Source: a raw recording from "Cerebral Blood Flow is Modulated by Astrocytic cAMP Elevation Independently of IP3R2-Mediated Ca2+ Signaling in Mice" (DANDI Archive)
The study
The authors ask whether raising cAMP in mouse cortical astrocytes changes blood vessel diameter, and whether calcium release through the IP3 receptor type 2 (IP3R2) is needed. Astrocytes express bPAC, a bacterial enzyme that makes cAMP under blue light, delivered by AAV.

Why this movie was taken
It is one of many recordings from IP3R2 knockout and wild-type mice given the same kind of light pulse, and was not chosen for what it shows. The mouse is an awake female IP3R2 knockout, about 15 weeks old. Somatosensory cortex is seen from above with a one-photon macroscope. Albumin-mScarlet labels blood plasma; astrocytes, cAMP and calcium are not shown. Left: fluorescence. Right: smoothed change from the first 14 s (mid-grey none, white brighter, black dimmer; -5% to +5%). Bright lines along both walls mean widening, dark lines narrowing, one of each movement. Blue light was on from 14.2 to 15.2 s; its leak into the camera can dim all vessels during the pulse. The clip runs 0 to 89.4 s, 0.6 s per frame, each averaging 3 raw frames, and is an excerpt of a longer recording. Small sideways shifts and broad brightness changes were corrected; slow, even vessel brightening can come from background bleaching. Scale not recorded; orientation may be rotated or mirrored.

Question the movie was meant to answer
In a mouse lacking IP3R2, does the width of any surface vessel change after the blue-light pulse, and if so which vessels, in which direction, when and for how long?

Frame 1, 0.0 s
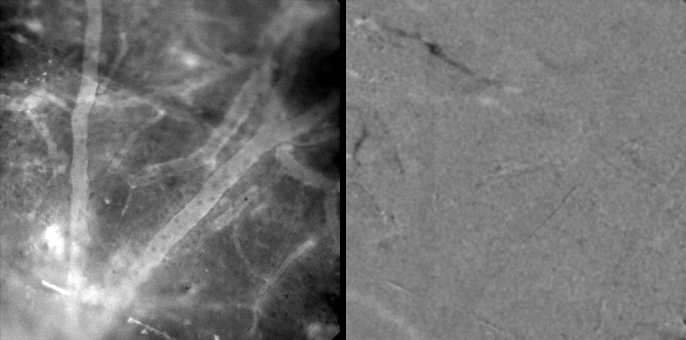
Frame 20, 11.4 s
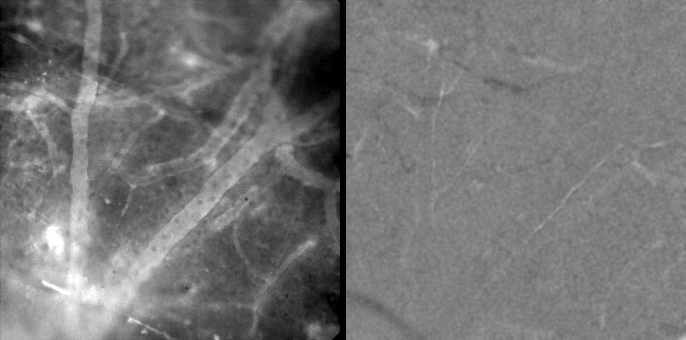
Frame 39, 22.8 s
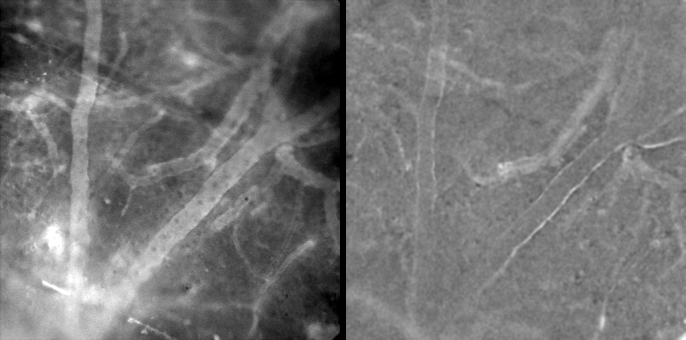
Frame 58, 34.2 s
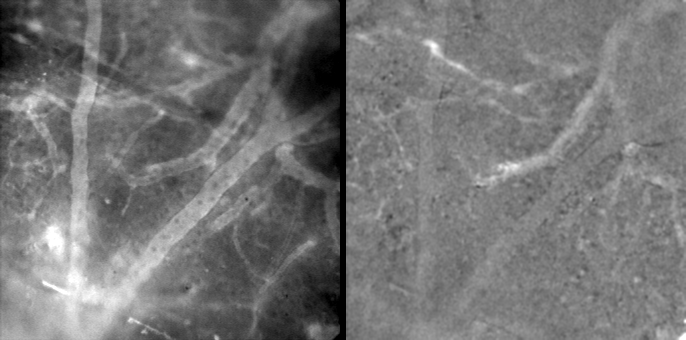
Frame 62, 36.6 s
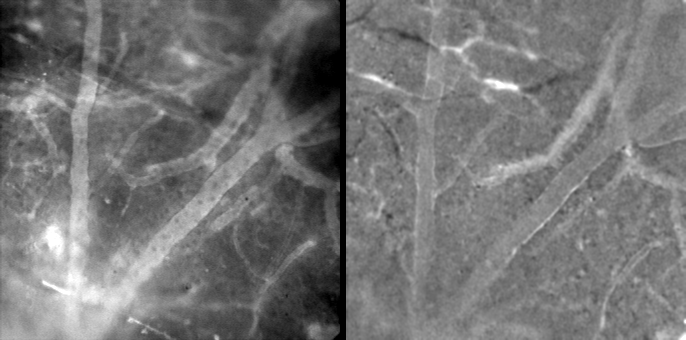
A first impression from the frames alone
Two mesh routes trade places: when one fills with plasma the other is dark, and similar patterns recur. Seen: at 2.4, 12.6 and 15.0 s the oblique route is bright while the path crossing at the bend is dark. At 27.6, 36.6 and 75.0 s the bend route is bright while part of the oblique route near the tissue edge is dark. The 27.6 and 36.6 s maps are strikingly alike: dark outer stretch, bright bend route, bright middle segment, dark stretch beyond it. Inference: the network may switch among a few preferred filling states, as two inlets competing for shared downstream vessels would, rather than fluctuate at random. Exclusion is incomplete, since both routes are partly bright at 75 and 76 s. Earlier notes describe rerouting but not reciprocity or recurring states. It is not explained by the light, because it is present from the start.

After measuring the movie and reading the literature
Plasma surges alternate between some mesh vessels
In a fine vessel mesh over the brain of one awake mouse, all 11 brightness surges in one small inlet came when a different branch was dimmer than usual, but the two routes first named opposed each other in only three brief episodes.

Tests that came out against the finding, or could not be run, come first. The two named routes do not oppose each other in general: 3 of 9 dips of the outer oblique stretch meet a bright outer bend route, no more than chance. Their correlation, -0.38, becomes +0.17 without three episodes near 27.6, 36.6 and 75 s. Significance depends on the control used, and fails in every slow-band test. The reader's last test, using uncorrected raw brightness, could not be run.

What is seen: whole segments of a fine mesh over the large vessels brighten and dim. In the three episodes the outer oblique stretch is dark and the outer bend route bright, with similar mesh maps (0.84, 0.77, 0.63). The early 'oblique bright' frames owe much to a small northern inlet; the outer oblique stretch is dim at 2.4 and 15 s.

That inlet gives the reciprocity that holds. All 11 of its surges met branch C1 below its trend (chance 6.5), and 12 of 15 C1 surges met a dim inlet (chance 7.2). Against the bend the result is 10 of 11 one way but 7 of 10 the other, not beyond chance. Correlation with C1 is negative in 10 of 10 nine-second blocks and stays significant across detrending choices, apart from one slow-band phase test at 0.08. In the first 26 s alone the inlet-bend relation is weak (-0.15). I picked this pair after looking, so I corrected over all 66 pairs.

Some apparent swapping is delay. A rhythm near 0.31 Hz advances along several segments, so the far limb opposes the upper arch because it lags by half a cycle. The inlet and oblique middle do not lock to it.

Preferred states are not established: one recurrence measure passes a covariance-preserving control and one fails.

Processing: no overlay could mix segments at different places, and averaging three raw frames cannot make slow opposition, but 0.6 s sampling could alias breathing into 0.31 Hz and blur fast transit. Broad-brightness division could add weak opposition; flank subtraction leaves the inlet-C1 result unchanged, which makes this unlikely. The view is a flat projection, so vessels that cross need not connect. The clip holds 450 of 1,600 raw frames, too few to count state returns.

Cause is untested. Haematocrit, meningeal depth and red-cell splitting are inferences. Widening accompanies 2 of 3 episodes, and three segments including C1 correlate with width, so a shared behavioural drive remains possible. None of 5 other movies was shown to repeat it. Nearest known is PMC6750893, which reports negatively correlated junction outflows; what remains is one example, in one mouse, in a superficial mesh. The source paper was not found.

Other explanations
1. Transit delay of one travelling pattern alone, about 20%. For: ordered phase; explains A5 v D arch. Against: N v C1 -0.71 below 0.15 Hz, with its minimum at zero lag. 2. Behaviour (movement, straining) changing meningeal inflow, about 15% as sole cause; could trigger the episodes. For: long vessel widens at 27.6 s (+7.5%) and 75.6 s (+4.5%), so 2 of 3 episodes. Against: only +0.3 to +0.4 SD at 36.6 s; largest widening, 67.2 s, has no such pattern; A1/B1 v width r -0.16/+0.13, not significant. C1 (+0.28), A2 (-0.33) and A3 (-0.27) do relate to width, so a shared drive on some segments is not excluded. 3. Network switching among a few filling states, about 5%. For: three similar episodes, one recurrence measure and the clustering excess. Against: 3 of 9 dips, second recurrence measure fails, no long dwell seen. 4. Artefact, about 5%: see full report. 5. Light/cAMP: unsupported, fluctuations precede light; 0.31 Hz amplitude rose after light in D arch (1.2 to 2.8) and fell in A2 (2.9 to 1.4), n=1.

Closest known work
Nearest: PMC6750893 (Red blood cells stabilize flow in brain microvascular networks), passages opened, a check. Same: alternating red-cell distribution at a diverging junction gives negatively correlated outflow; it says most junctions show none. Differs: cortical capillaries, velocities, largely simulation. Left as new: one in vivo example in a superficial mesh, between an inlet and a branch whose connection is not established. PMC9270315, passages opened, a check: theory of self-sustained oscillation with a redundant vessel; cites in vivo red-cell flux fluctuation (Kimura 1996) and in vitro oscillation (Forouzan 2012), neither opened. PMC11757897, passages opened, a check: theory of multiple equilibria; no imaging of switching in the passages read. PMC4181491, opened in full, a check: awake mouse dural vessels mostly constrict in locomotion while pial vessels dilate; no plasma routing. PMC11931294, search result only, a check.

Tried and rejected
A1 v B1 as continuous opposites: not supported, 3 of 9 dips. Registration artefact: rejected, at most 0.1 px. All reciprocity as transit delay: rejected for N v C1, accepted for A5 v D arch. Episodes fully tied to vessel widening: 2 of 3 only. Automated replication screen: not specific. Discrete states: equivocal. Could not be run: uncorrected raw brightness, the other 1,150 raw frames, labelled red cells, depth, behaviour.

